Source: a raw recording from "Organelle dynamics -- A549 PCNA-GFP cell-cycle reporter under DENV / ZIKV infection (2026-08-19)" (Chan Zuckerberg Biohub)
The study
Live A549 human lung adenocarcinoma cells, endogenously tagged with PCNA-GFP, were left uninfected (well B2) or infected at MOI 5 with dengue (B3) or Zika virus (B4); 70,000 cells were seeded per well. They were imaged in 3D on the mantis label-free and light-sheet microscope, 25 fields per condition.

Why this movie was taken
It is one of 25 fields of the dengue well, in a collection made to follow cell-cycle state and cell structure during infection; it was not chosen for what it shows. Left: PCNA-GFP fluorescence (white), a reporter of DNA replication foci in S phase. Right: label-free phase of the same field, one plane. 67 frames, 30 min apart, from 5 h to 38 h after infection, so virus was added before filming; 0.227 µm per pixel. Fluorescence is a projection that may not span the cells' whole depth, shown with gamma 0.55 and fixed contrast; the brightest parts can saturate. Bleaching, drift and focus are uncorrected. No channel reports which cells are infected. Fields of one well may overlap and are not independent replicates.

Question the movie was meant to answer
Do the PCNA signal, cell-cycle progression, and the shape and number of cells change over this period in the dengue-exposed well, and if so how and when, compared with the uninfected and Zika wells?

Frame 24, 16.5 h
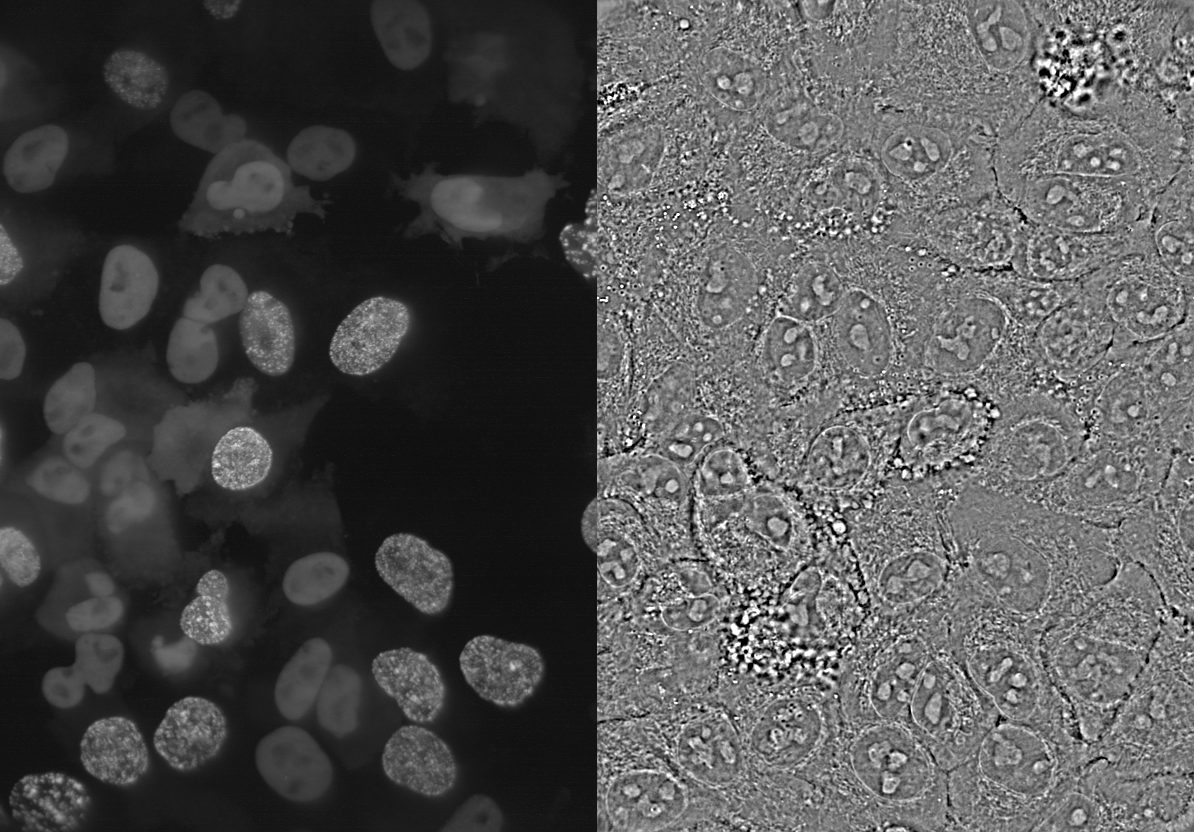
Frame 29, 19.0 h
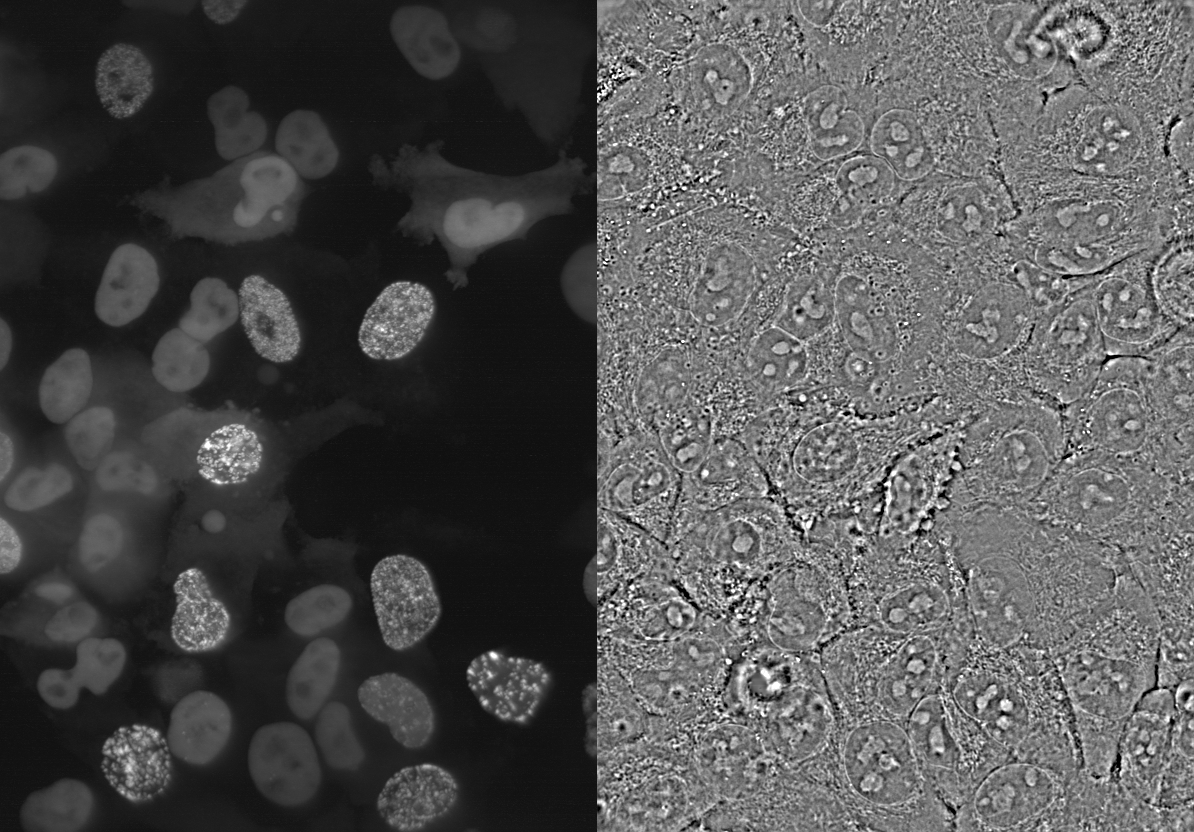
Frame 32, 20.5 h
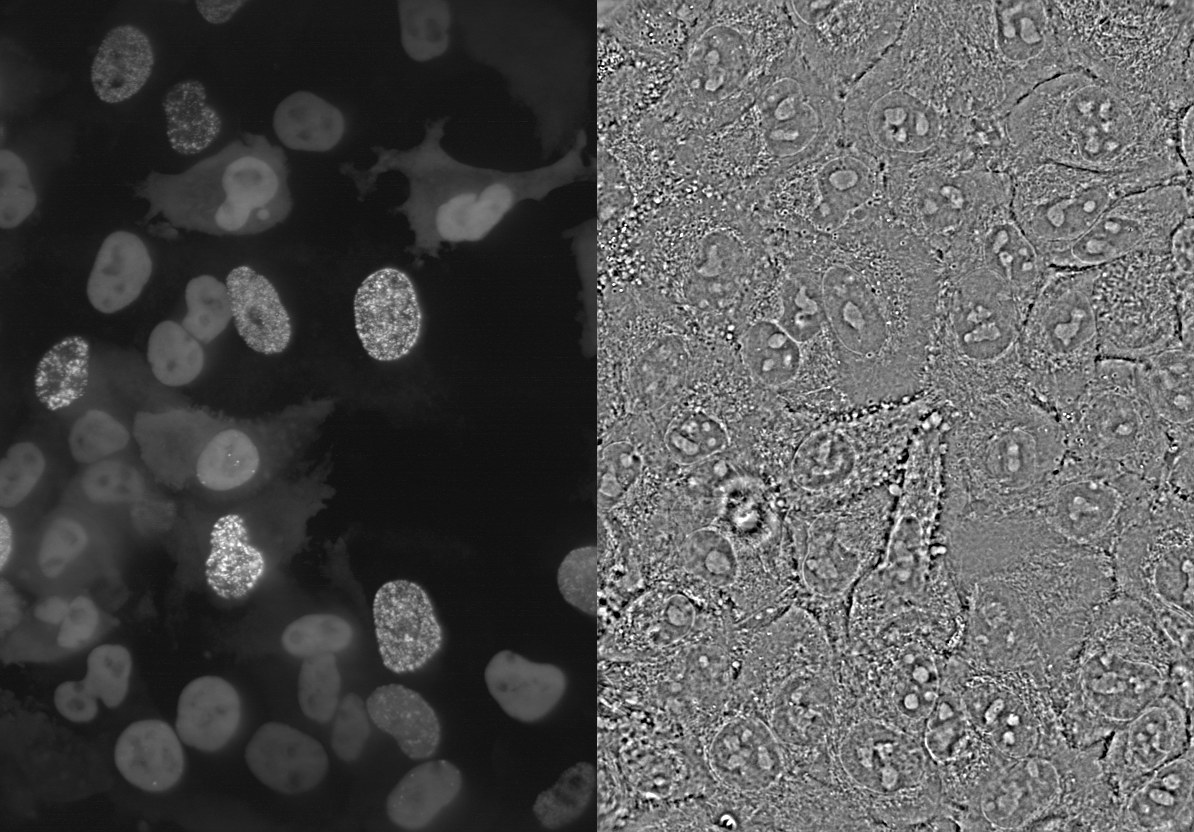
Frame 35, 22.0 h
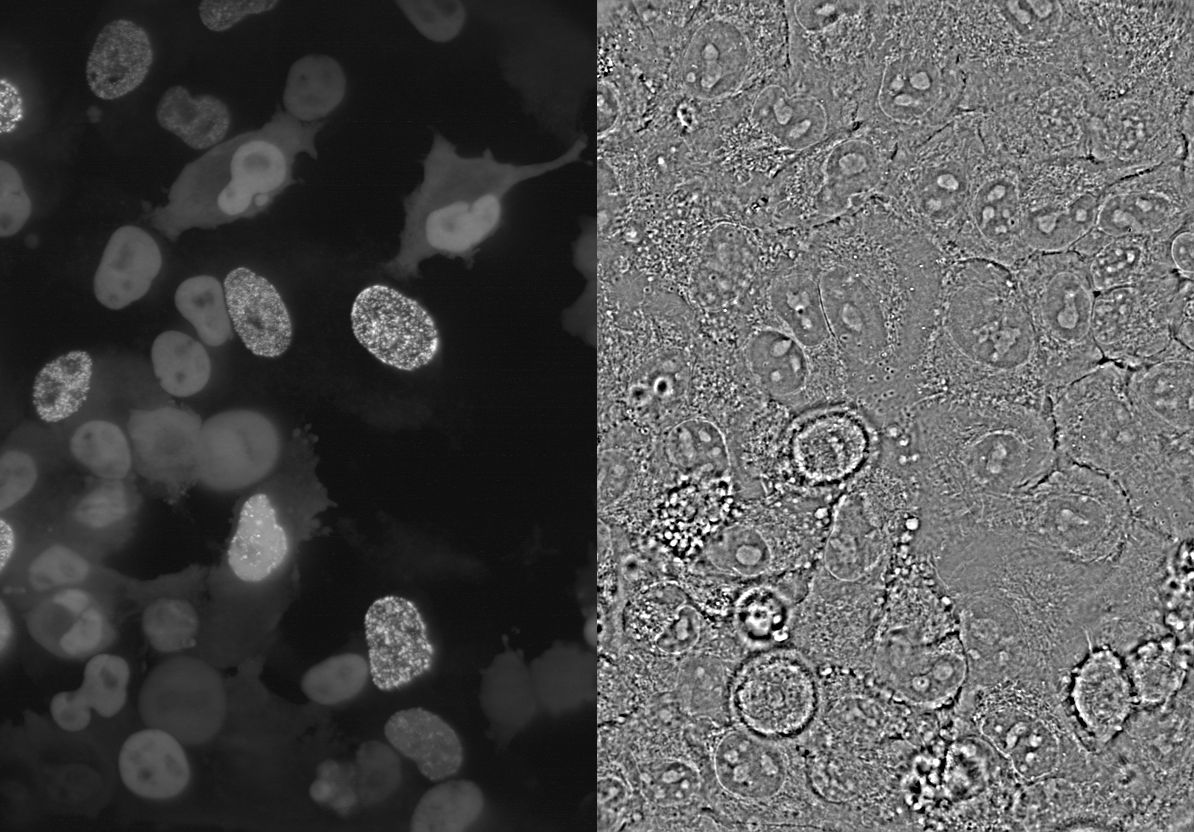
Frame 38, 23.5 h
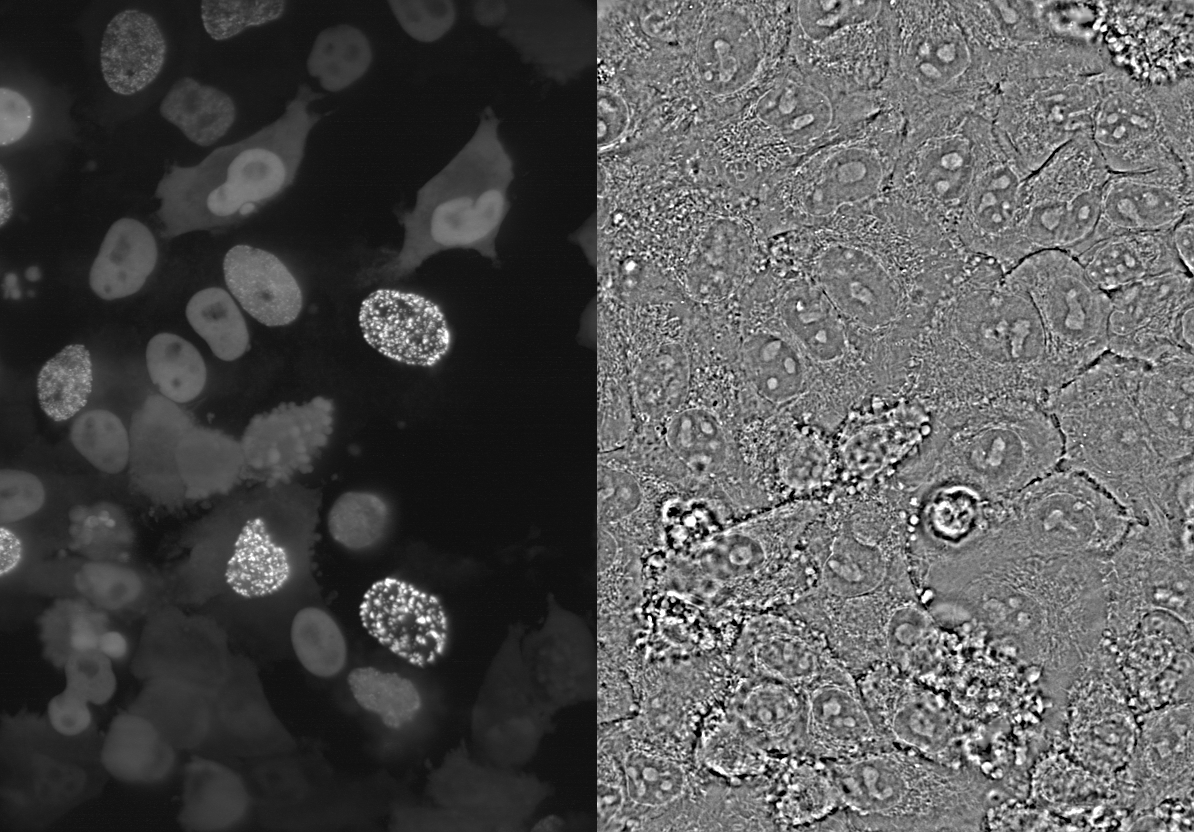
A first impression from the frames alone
Nuclei leave S phase in two ways: an abrupt exit after coarse late foci, or a slow fade with no clear late pattern, and all three faders died. Seen: several nuclei (central, lower-left and bottom-right at 20.0-20.5 h) gather PCNA into a few large clusters and then clear them within 30 min. Several of these, including the central one, later rounded or divided. The oval nucleus behaves differently. It has fine foci from 16.5 h that fade around 23.5 h to a fine grain lasting to 30.0 h, without an evident large-cluster stage, and the cell crumples at 30.5 h. The lower-right nucleus thinned at 17.0-17.5 h, kept a speckle for about 5 h and crumpled by 23.5 h. The upper-left one smoothed around 26 h, was faintly speckled at 27.5 h and collapsed by 28 h. Known: late S normally shows fewer, larger foci as heterochromatin is copied. Inference: the faders may stop before late domains are copied (replisome disassembly, nucleotide shortage, checkpoint signalling), and the pattern may predict death. Against it: only three cells, and the pinched nucleus exited abruptly yet also died.

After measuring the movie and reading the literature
DNA-copying spots vanish mid-S phase, sometimes reversibly
In dengue-exposed wells ten cells, and in a Zika-exposed well one, suddenly lost most PCNA spots from their nucleus while apparently still copying DNA; six of the ten died before finishing, some recovered, and none of the two uninfected films showed it, though too few cells were counted to blame the virus.

The tests that would settle this were not available: DNA synthesis was not measured, no channel marks infected cells, there is one well per condition, and dengue fields are about twice as crowded as uninfected ones. What follows is a description of PCNA behaviour, with cause and mechanism untested.

As a cell copies its DNA, PCNA gathers into many fine foci, then a few large clusters, and then clears. The first reader saw three nuclei skip the cluster stage and called it a slow fade. The skipping is real in 3 of 3, but the loss is a step. The oval nucleus falls from contrast 0.186 to 0.080 in an hour, then keeps a weak speckle for seven hours before crumpling. The other two step at 17.5 h and 26 h.

The most informative cell was cited as a counter-example. The pinched nucleus lost nearly all foci at 21.5 h, stayed diffuse for nearly two hours, reloaded PCNA, formed late clusters and cleared. A nucleus in another dengue field also resumed, and others flickered. Reversal argues against normal completion and against a purely one-way death programme.

I count ten such nuclei in three dengue fields, one in Zika and none in two uninfected fields (692, 318 and 412 S-nucleus-hours). Six of the ten died before completing S. One (k17) stayed intact with residual foci for over ten hours; it had coarsened first and may be an incomplete late exit. Shuffled scoring, only partly blind, gave seven dengue nuclei, one Zika and none of 13 uninfected drops. A strict automatic rule gave only three dengue nuclei, all in this movie, one Zika and no uninfected. A condition difference is therefore suggestive, not established. In one touching pair, one nucleus finished S and its cell divided while the other collapsed and died, so the event is not field-wide.

Projection is unlikely to create the step, because residual foci stay sharp and most neighbours keep theirs. It does make totals unreliable: ordinary exits appear to lose 37-39% of signal, and apparent totals in collapses range from 0.67 to 0.99. Release of PCNA into the nucleoplasm is supported in some nuclei only.

The best explanation is nucleus-wide replication stalling. Hydroxyurea gives the same appearance: rapid PCNA removal, a residue, and return on restart (PMC11765805). The integrated stress response slows forks within an hour (PMC7366693) and is one possible route. New here is the appearance of this in undrugged single cells of a virus-exposed culture. Whether exit type predicts death was not tested. Next: EdU, RPA and viral antigen staining after a filmed collapse, density-matched controls, and blind scoring of all 75 fields.

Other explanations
1. Early step of a death programme (about 30%, may overlap). For: 6 of 10 died before completing S, k94 and 0069 k25 within about 2 h. Against: k124 and k193 resumed and k17 survived over 10 h. Some nuclei die with little preceding step (0134 k197, Zika k61).
2. Crowding, debris, nutrients or phototoxicity rather than virus (about 40% for cause). For: roughly 40 segmented objects per dengue field against about 20 uninfected. Equal illumination is assumed. Not separable here.
3. Focus or projection artefact (below 5% for the step itself). Residual foci stay sharp. But projection does limit the PCNA budget: ordinary exits also appear to lose 37-39% of total signal, so totals are not quantitative. Among collapses total was 0.89-0.99 in k181, k94, k124 and Zika k23, but 0.67-0.79 in k35, 0069 k25, 0134 k25 and k193; the darkest tenth did not brighten in k35 (0.99) or 0134 k25 (0.96). Release into the nucleoplasm is therefore supported in some nuclei only.
4. Early-S burst dimming: explains rejected hits (k25, k46, probably k134 in the main movie and 0069 k265), not the named cells, which had been in S for about 6-11 h.
5. Normal completion with late clusters missed (below 10% for the named cells; likelier, perhaps 40%, for k17, which did coarsen first). Reloading in k124 argues against it there.

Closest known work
Nearest, opened at passages: PMC11765805. Live PCNA/RPA1: hydroxyurea removes PCNA foci (half-time 2.1 min), leaves about 17.6% per fork, and washout restores foci and normal cycling. Same: rapid loss, residual foci, reversal. Left as new: the same appearance arising without added drug in individual cells of virus-exposed cultures, with flicker and frequent death.
PMC7366693 (opened at passages): the integrated stress response, which infection can trigger, slows forks within 1 h; authors suggest that antiviral ISR would diminish DNA synthesis. No live PCNA.
PMC7619400 (opened at passages): without the replication checkpoint, PCNA/RFC are depleted, forks do not restart, S does not finish, cells die. Drug treatment, no infection.
Abstracts only: PMC9606669 (Zika and double-strand breaks); PMC9937006 (coronavirus and S arrest); PMC3447815 (live PCNA S substages).
Ten searches found no live PCNA study of flavivirus-infected cells; a planned last one was refused, so absence is weak.

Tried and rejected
Slow fade: rejected. "All faders die": true for the 3 named, not for all 10. Clean separation at contrast 1.1: withdrawn, ranges overlap. Uniform PCNA conservation: withdrawn. Strict automatic rule: 3 dengue, 1 Zika, 0 uninfected, not a clear difference; it also misses k94, 0069 k25 and 0134 k25, so sensitivity is low. Raw low-contrast drops (dengue 18, Zika 4, uninfected 0) include edge nuclei, early-S dimming, dead cells and late exits. Main k134 dims at f34-36 and survives to f67; ambiguous, not counted. Fates of ordinary exits were not scored rigorously, so whether exit type predicts death remains untested. Uninfected 0098 k75 is a dim edge nucleus, not a collapse.

